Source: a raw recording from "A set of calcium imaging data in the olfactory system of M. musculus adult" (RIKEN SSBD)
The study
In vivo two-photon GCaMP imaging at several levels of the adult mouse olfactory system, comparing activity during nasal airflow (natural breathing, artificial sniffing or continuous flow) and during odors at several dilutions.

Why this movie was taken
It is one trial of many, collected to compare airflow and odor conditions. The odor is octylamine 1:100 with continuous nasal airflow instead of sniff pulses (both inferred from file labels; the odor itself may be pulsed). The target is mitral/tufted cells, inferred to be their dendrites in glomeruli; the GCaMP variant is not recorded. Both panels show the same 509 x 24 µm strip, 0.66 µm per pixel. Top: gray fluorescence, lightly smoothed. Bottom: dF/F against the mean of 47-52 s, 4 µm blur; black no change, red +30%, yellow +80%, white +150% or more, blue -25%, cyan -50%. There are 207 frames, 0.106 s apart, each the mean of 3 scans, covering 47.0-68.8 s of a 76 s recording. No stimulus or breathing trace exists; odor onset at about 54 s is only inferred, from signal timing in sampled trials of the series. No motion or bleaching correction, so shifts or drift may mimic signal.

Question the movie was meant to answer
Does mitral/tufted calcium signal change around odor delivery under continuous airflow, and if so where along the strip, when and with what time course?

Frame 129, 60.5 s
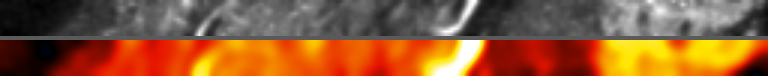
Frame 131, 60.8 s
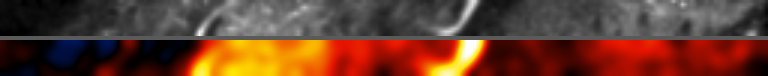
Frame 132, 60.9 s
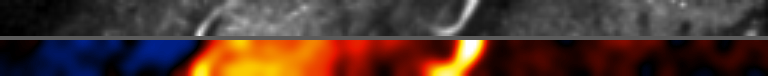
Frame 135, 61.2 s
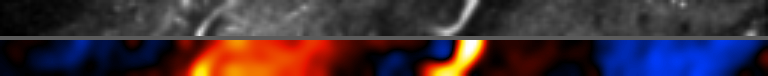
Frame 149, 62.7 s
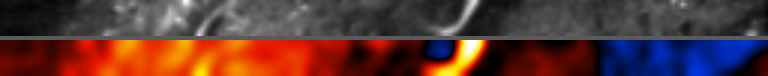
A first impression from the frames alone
Sharp-bordered suppression below baseline starts only after the last wave in the most strongly and reliably driven compartment. Seen: the compartment follows ten waves with little fading, then falls below baseline from 61.0 s, reaches about -25% near 61.7 s and returns near baseline by about 63.7 s. The suppressed area has nearly the same border as the first activation, and neuropil just across the border stays slightly positive. Inference: the after-effect is confined to one glomerulus and implies tonic drive that can be removed, possibly maintained by continuous airflow. Reduced sensory release, tonic periglomerular inhibition or an intrinsic afterhyperpolarization shared by sister cells could each do it. It could serve as an odor-off signal.

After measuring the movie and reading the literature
Odor-driven glomerulus dips below rest after odor
In 3 of 3 recordings of the same strip of mouse olfactory bulb, one odor-driven unit fell well below its resting signal for about two and a half seconds after octylamine pulses stopped; similar after-odor suppression is already in print, and the cause here is untested.

What cannot be tested comes first. There is no trial without odor, no airflow-off trial, no structural or glutamate channel and no drug. The cause is therefore unknown, and the sample is three trials of one strip, presumably from one animal.

Within that limit the observation holds in 3 of 3 movies. The compartment follows ten odor waves, then drops below rest for about 2.4 s, with minima of -40%, -49% and -62%, all at 61.8 s. Trial 17's color panel shows about -25% because its detector offset is kept. Focus shifts are small, nothing is clipped to zero, and the edge lies within about 1.6 µm of the activation edge in the main movie. Frame averaging, smoothing and the short excerpt could change the depth and blur the border, but would not create a repeated dip below a flat baseline. The reader missed the later overshoot.

Two parts of the reading are too strong. The dip is not exclusive: other regions fall by 15-22% at times in every trial. It does not follow drive: over 15 region-trials the relation is weak and not significant, and the deepest dip comes where this compartment's relative response is smallest.

The idea of removable ongoing drive is supported, since the signal goes below rest. Trial 20, the only periodic-airflow trial, adds a clue. After odor the compartment lacks clear peaks at the first two air pulses, while its neighbor pulses strongly, so air was arriving. Its pulse amplitude is 0.29 of normal in the first 1.5 s and 0.96 by 62.3 s. That loss is briefer than the dip, is partly explained by lower overall signal, and is shared: 3 of 5 regions lose amplitude and 2 of 5 gain. It is thus a lead from one trial, not a demonstration of glomerulus-specific gating. That continuous airflow maintains the drive in the main movie remains untested.

Reduced sensory release and local inhibition are about equally likely; afterhyperpolarization is less so. Imaging sensory axons or glutamate in the same glomerulus, with airflow on and off, would decide.

The nearest paper opened, PMC13066794, already reports suppression of odor-excited glomeruli after odor in mitral/tufted dendrites. PMC8578712 covers suppression during odor. What remains as new is only the missed air pulses, in 1 of 1 trials. The probable source, Iwata and colleagues 2017, could not be read and may plot these traces. I withdraw my earlier suggestion of a fixed floor, because averages over 0.6 s do not agree well. The result is real, modest, and a new case of a known kind.

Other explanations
None of rivals 1-3 can be separated from reduced sensory drive (about 40%) with these data.

1. Local inhibition (periglomerular or other): about 40% as main cause. For: matching edge; Moran et al. find mitral/tufted suppression during odor persists with GABA-B block. The mixed gain and loss across regions fits either inhibition or differing receptor inputs.

2. Intrinsic afterhyperpolarization of sister cells: about 10%. For: follows strong activity. Against: no relation of dip to drive over 15 region-trials. Untested directly.

3. Airflow stopped or changed at odor-off: under 5% as sole cause. The neighbor and C keep pulsing in trial 20. A smaller pressure change with the valve is not excluded, and flow in the continuous trials was not recorded.

4. Motion, focus or bleaching: under 3%. Small shifts, recovery, overshoot, 3 repeats.

5. Inflated baseline: under 3%. Trial 20 reaches -62% against a pre-odor trough of -32%; trials 17 and 18 have flat baselines.

6. Indicator undershoot or hemodynamic darkening: about 5%. Against: sharp edge and missed air pulses. Not excluded without a structural channel.

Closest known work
Nearest: PMC13066794 (iScience 2026; passages opened). Same: two-photon GCaMP6f imaging of mitral/tufted dendrites in glomeruli; glomeruli excited by odor are suppressed after it ends, for seconds; mechanism left open, sensory adaptation alone judged insufficient. Different: population vectors over many glomeruli and odors. Left as new: only the missed air pulses under artificial periodic airflow, seen in one trial. I did not find such a test in the passages read.

PMC8578712 (passages opened). Same: GCaMP6f falls below baseline, read as inhibition of ongoing spiking, largely not presynaptic. Different: measured during odor to 0.5 s after.

PMC6597857 (passages opened). Same: artificial inhalation; detecting suppression depends on baseline activity; some superficial tufted cells respond to clean air. Different: inhalation-linked suppression, not odor-off.

PMC4585128 (abstract; opened by keyword, no match). Same: habituation attributed to reduced peripheral input. Different: weaker later responses, not a dip below rest.

PMC3610170 (passages opened). Caution: altered sniffing at odor offset can mimic OFF responses in awake mice.

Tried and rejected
- Fixed floor (withdrawn from my first draft): single-frame minima agree (0.145-0.151), but lowest 0.63-s means are 0.155, 0.147, 0.170 and 61.3-62.2 s means 0.159, 0.150, 0.190. Display scaling per file is unknown.
- "The neighbor alone keeps its air response": C does too; middle and L lose it.
- "L hardly drops in trial 20": it dips to -15%.
- Within-A match of suppression to evoked change: raw -0.79 to -0.86 is inflated by brightness; as dF/F it is -0.38, -0.50, -0.53.
- "Strongest drive gives the dip": not supported.
- Motion, duplicates, clipping to zero, baseline fluctuation: rejected.
- Bright spot as reference: -1%, +8%, -5% in suppression across trials 17, 18, 20, so only a rough control.
- Processing: averaging 3 scans gives 0.106-s frames, fast enough for 0.6-s pulses; heartbeat could alias but would not give a repeatable 2.4-s dip. Smoothing blurs the border. The 47-s excerpt start fixes the baseline to 5 s, and black-level subtraction inflates depth. Neither creates the drop below the pre-odor level. If the strip is a projection or one plane is not recorded.

